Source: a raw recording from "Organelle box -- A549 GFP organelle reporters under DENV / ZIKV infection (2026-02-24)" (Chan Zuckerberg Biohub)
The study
Live A549 human lung adenocarcinoma cells, each well carrying one GFP-tagged organelle marker, were imaged in 3D every 6 h on a spinning-disk confocal in Dengue-infected, Zika-infected and two uninfected wells. With this marker there are 9 Dengue fields, 9 Zika fields and 17 uninfected fields.

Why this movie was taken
It is one field of many in a collection pairing organelle reporters with label-free phase under infection; it was not chosen for what it shows. This is well D5, Zika virus. Left: GFP-tagged RAB11A, a marker for recycling endosomes, as a maximum projection that may not span the full cell depth (gamma 0.7, fixed contrast, bright parts can saturate). Right: label-free phase of the same field, one plane. Scale 0.352 µm per pixel. Four frames, at 0, 6, 12 and 18 h after the first; filming began a few hours after virus was added, dose not given. No channel reports which cells are infected. Cells can move, divide or detach unseen between frames. Bleaching, drift and focus are uncorrected. Fields of one well may overlap and are not independent replicates.

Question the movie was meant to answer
Do the RAB11A signal, its distribution, or the cells' shape and number change over 18 h in a Zika-virus well, and does any change differ from uninfected wells?

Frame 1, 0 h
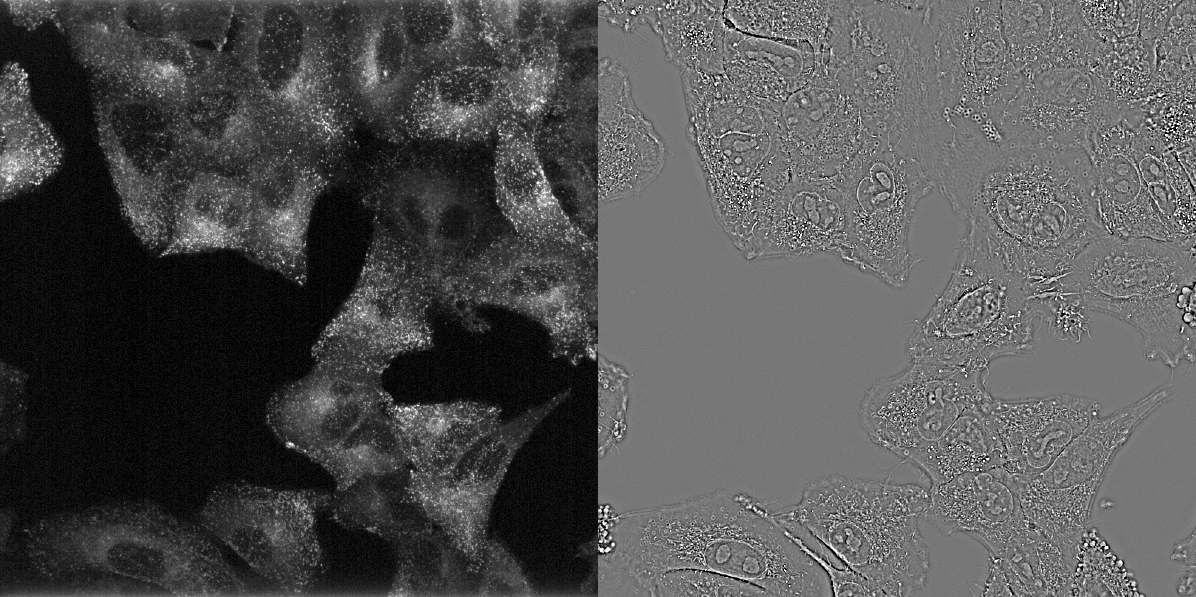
RAB11A is a small GTPase that, in its active GTP-bound form, sits on recycling endosomes and recruits motor adaptors and tethers. These endosomes return internalised receptors and adhesion proteins to the plasma membrane, many by way of a compartment near the centrosome. Zika virus enters by endocytosis, replicates on remodelled ER and leaves through the secretory pathway. Work on related flaviviruses implicates RAB11 in late trafficking or release, so infection could plausibly redistribute this marker, though stress or crowding could too.

At this first time point the A549 cells keep an ordinary recycling layout. Fine RAB11A puncta fill the cytoplasm, many cells have a denser patch beside the nucleus, probably the pericentrosomal compartment, and in some the puncta gather along free edges, where recycled membrane could supply protrusions. Nuclei exclude the marker. Overall brightness differs between neighbours, including one large, dim cell that appears multinucleate, probably reflecting reporter expression more than infection.

The cells form a spread, incomplete sheet with open space to move into. Phase shows flat cells with clear nucleoli and granular cytoplasm; only a few vesicle-rich or rounded bodies lie at the margins. I see no widespread cytopathic effect, but virus was added hours ago, so this is no pre-infection baseline, and infected cells cannot be identified.

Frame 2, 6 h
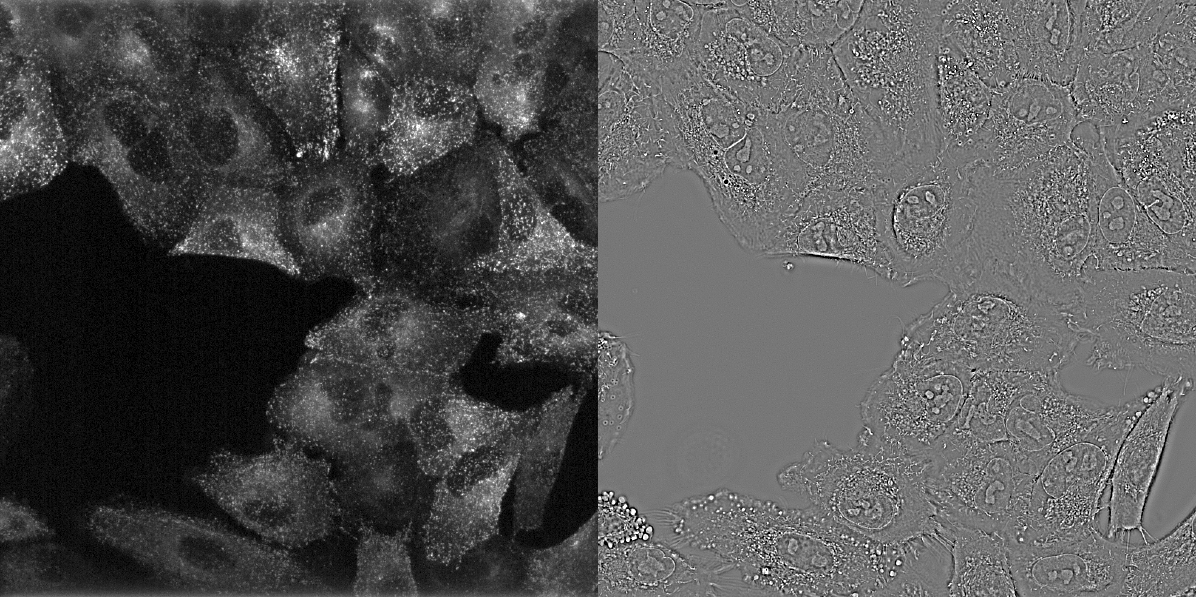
The sheet is closing its gaps, so these cells still spread and migrate several hours into virus exposure. The narrow cleft between the upper and central groups has largely filled, now occupied by a cell with RAB11A around its nucleus, densest on one side, and the smaller opening beside the central cells has shrunk. Adhesion turnover during such movement needs receptor recycling, which RAB11A commonly supports, though this movie does not test that.

The marker keeps its layout of scattered puncta plus juxtanuclear patches. Some central cells look hazier, with fewer distinct puncta; focus or cell thickness could explain this as well as a real shift. The large dim cell stays dim, consistent with low reporter expression.

Phase shows one narrow cell with sharp, taut sides near the small opening, and more large vesicles in a cell at the lower margin. These may be tension, stress or early infection, but are too isolated to attribute to Zika. There is no obvious widespread cell loss.

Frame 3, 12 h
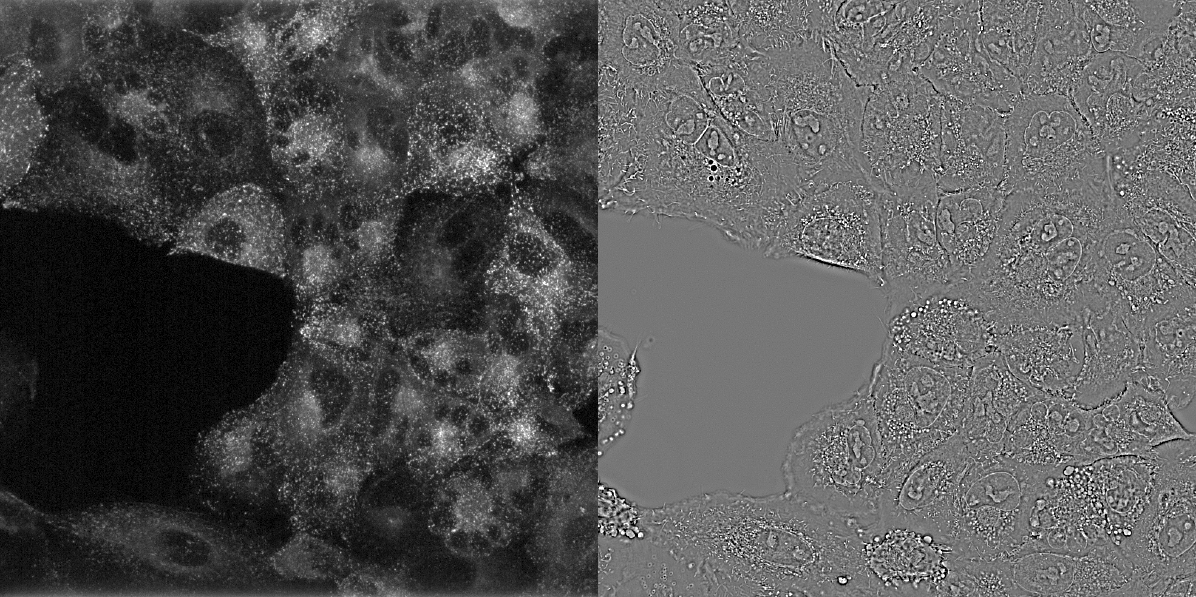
The recycling compartment of several cells now sits as a rounded, hazy RAB11A patch pressed against the nucleus, especially in the central group, while peripheral puncta persist. The change is one of form in some cells, not field-wide compaction: patches per cell area and their contrast with the surrounding cytoplasm stay close to the 0 and 6 h values. In one dim lower cell the patch fills a round granular body about 8 µm wide that dents the nucleus. Clustering around the centrosome could produce this in any crowded cell. Zika gathers ER into perinuclear replication compartments of 50–300 µm² in other cultured cells (PMC10754076), which could also displace recycling endosomes, but nothing here marks infection.

The sheet is still closing: the small opening is nearly gone, and the large gap has shrunk by about a sixth since 6 h. Central and lower cells, already touching, now share a continuous smooth, concave margin along it, which suggests shared tension. Two smaller cells lie near where one cell stood beside the gap, possibly after a division.

Phase shows a few more vesicle-rich cells. In one at lower right, the bright vesicles, 1–2 µm across, do not account for the dark voids around the RAB11A patch. The voids are 5–7 µm wide, and two match round, thin-rimmed outlines; in a neighbouring cell such outlines contain nucleolus-like bodies. These voids are therefore probably nuclear lobes folded around the patch, or else large vacuoles, rather than swollen recycling endosomes. There is no widespread detachment.

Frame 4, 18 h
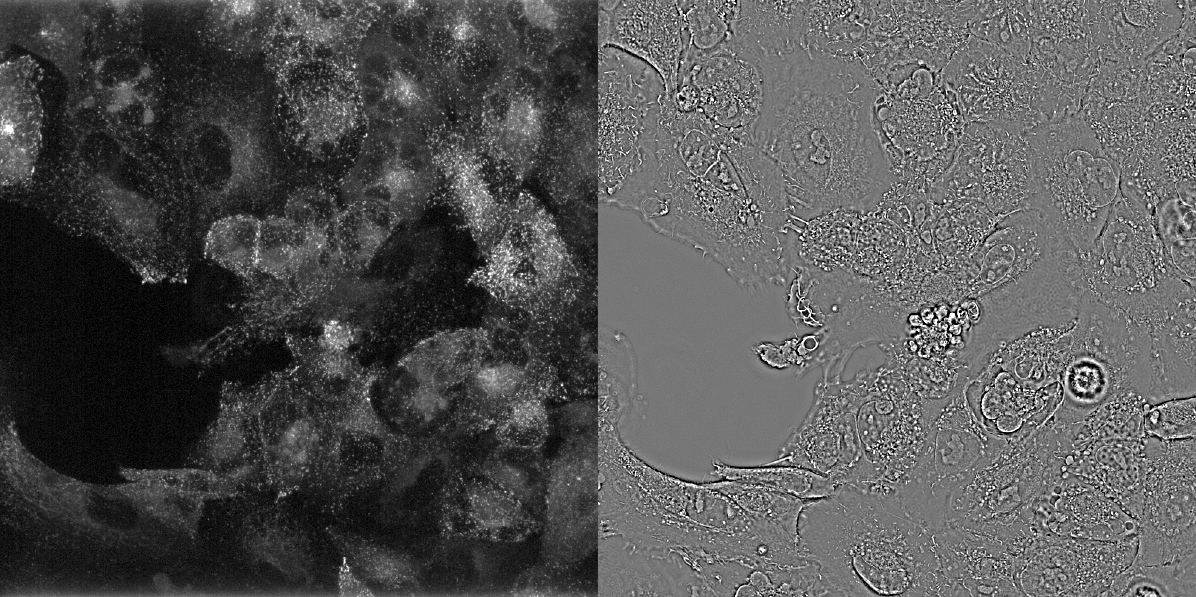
Individual cells are now failing or under stress while the sheet around them holds together. The vesicle-rich cell near the gap has probably collapsed, as a cluster of blebs with condensed RAB11A sits in its place, suggesting apoptosis. Nearby lies a lobulated body with smooth lobes 7–9 µm wide, set in a clear cavity; hazy RAB11A fills its centre, between lobes that hold little. It could be a dying cell enclosed by a neighbour, a cell contracting in place, or one with large vacuoles or a lobed nucleus. In the upper group another cell has rounded up, with RAB11A in solid clumps between small round voids. A round, out-of-focus body beside the lobulated one may be detaching or dividing; uninfected wells also contain rounded cells.

Neighbours still close the large gap, which has lost nearly a third of its 12 h area: the lower cell has spread into it, and a thin, dim process reaches in from the inner edge. There the smooth margin has become ragged, with shed or retracting fragments, while the lower margin stays taut and concave.

RAB11A remains mixed, with hazy juxtanuclear patches in some cells and dispersed puncta in others. Two adjoining cells carry RAB11A along their shared border, possibly recycling membrane to a new contact. The lower-right cell has lost most of its bright vesicles but shows a few large vacuoles and keeps its RAB11A patch, so vesicles need not mean death.

Cells across the field look more coarsely textured in phase than at 12 h. The share of cell area with strong texture rose from 7% to 19%. Another field of this well shows a similar rise, but four uninfected fields do not. That could reflect infection, but one well cannot separate it from a well effect.

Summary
RAB11A marks recycling endosomes, which return internalised receptors and adhesion proteins to the cell surface, partly through a compartment near the centrosome. At 0 h these A549 cells carried scattered puncta, many with a denser patch beside the nucleus, in an incomplete sheet. By 6 h cells had spread into the narrow cleft. By 12 h the small opening was nearly gone and the large gap had a smooth, concave edge, suggesting shared tension. Some cells then held rounded, hazy patches pressed against the nucleus, though such patches were no denser across the field. At 18 h the layout was mixed. The large gap had shrunk from about 11,300 to 5,400 µm², and its inner edge had become ragged. A bleb cluster with condensed RAB11A lay where a vesicle-rich cell had stood at 12 h, probably its remains. Nearby lay a lobulated body in a clear cavity, and another cell had RAB11A in solid clumps. The sheet as a whole survived.

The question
RAB11A shows no field-wide change that differs from uninfected wells. Patches stayed at 8–10 per 10,000 µm² of cells, against 8–11 in four uninfected fields. Mean signal per cell area fell about 14% here and 15% in a second Zika field, against 0–16% in uninfected fields, so the fall could be bleaching or thinning. Cells closed the sheet steadily: open space fell from 34% to 24, 18 and 12% of the field. Uninfected fields ended with 11–42% of their starting open space, this one with 37%, so spreading was not clearly impaired. Cell number was not measured reliably, and spreading, immigration and division cannot be separated.

The cells' texture is the possible difference. Strongly textured cell area in phase rose from 7 to 19% here and from 10 to 21% in the second Zika field, while in four uninfected fields it stayed level or fell from 0 to 18 h. Uninfected cells can reach similar values (21% in one field at 6 h), and vesicle-rich and rounded cells occur there too. With one Zika well, possibly overlapping fields and no infection marker, this suggests but does not establish a viral effect.

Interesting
1. At 18 h RAB11A lines the border between two adjoining cells, near where one cell stood at the gap edge at 12 h. They may be recent daughters, as RAB11 supports late cytokinesis in other cells, or neighbours building a contact. The line is clear; its origin is uncertain. Imaging every few minutes with midbody and E-cadherin labels would decide.

2. Round voids 5–7 µm wide surround some hazy RAB11A patches at 12 h. Several match thin-rimmed outlines, some with nucleolus-like bodies, so they are probably nuclear lobes wrapped around the patch; large vacuoles remain possible for others. Zika gathers ER into perinuclear compartments in other cultured cells (PMC10754076), but crowding or an ordinary centrosomal compartment could also indent a nucleus. A DNA stain, a nuclear-envelope marker and viral NS3 staining, with controls, would test this.

3. At 18 h the lobulated body lies close to the bleb cluster. It could be an engulfed dying cell, a cell contracting in place, or virus-induced vacuolation. Zika causes vacuoles and apoptosis in neural progenitors, where death was minimal at 24 h after infection (PMC7697661); I have low confidence in any one cause. Faster imaging with annexin V and a fluid-phase tracer, then viral antigen staining, would separate these.

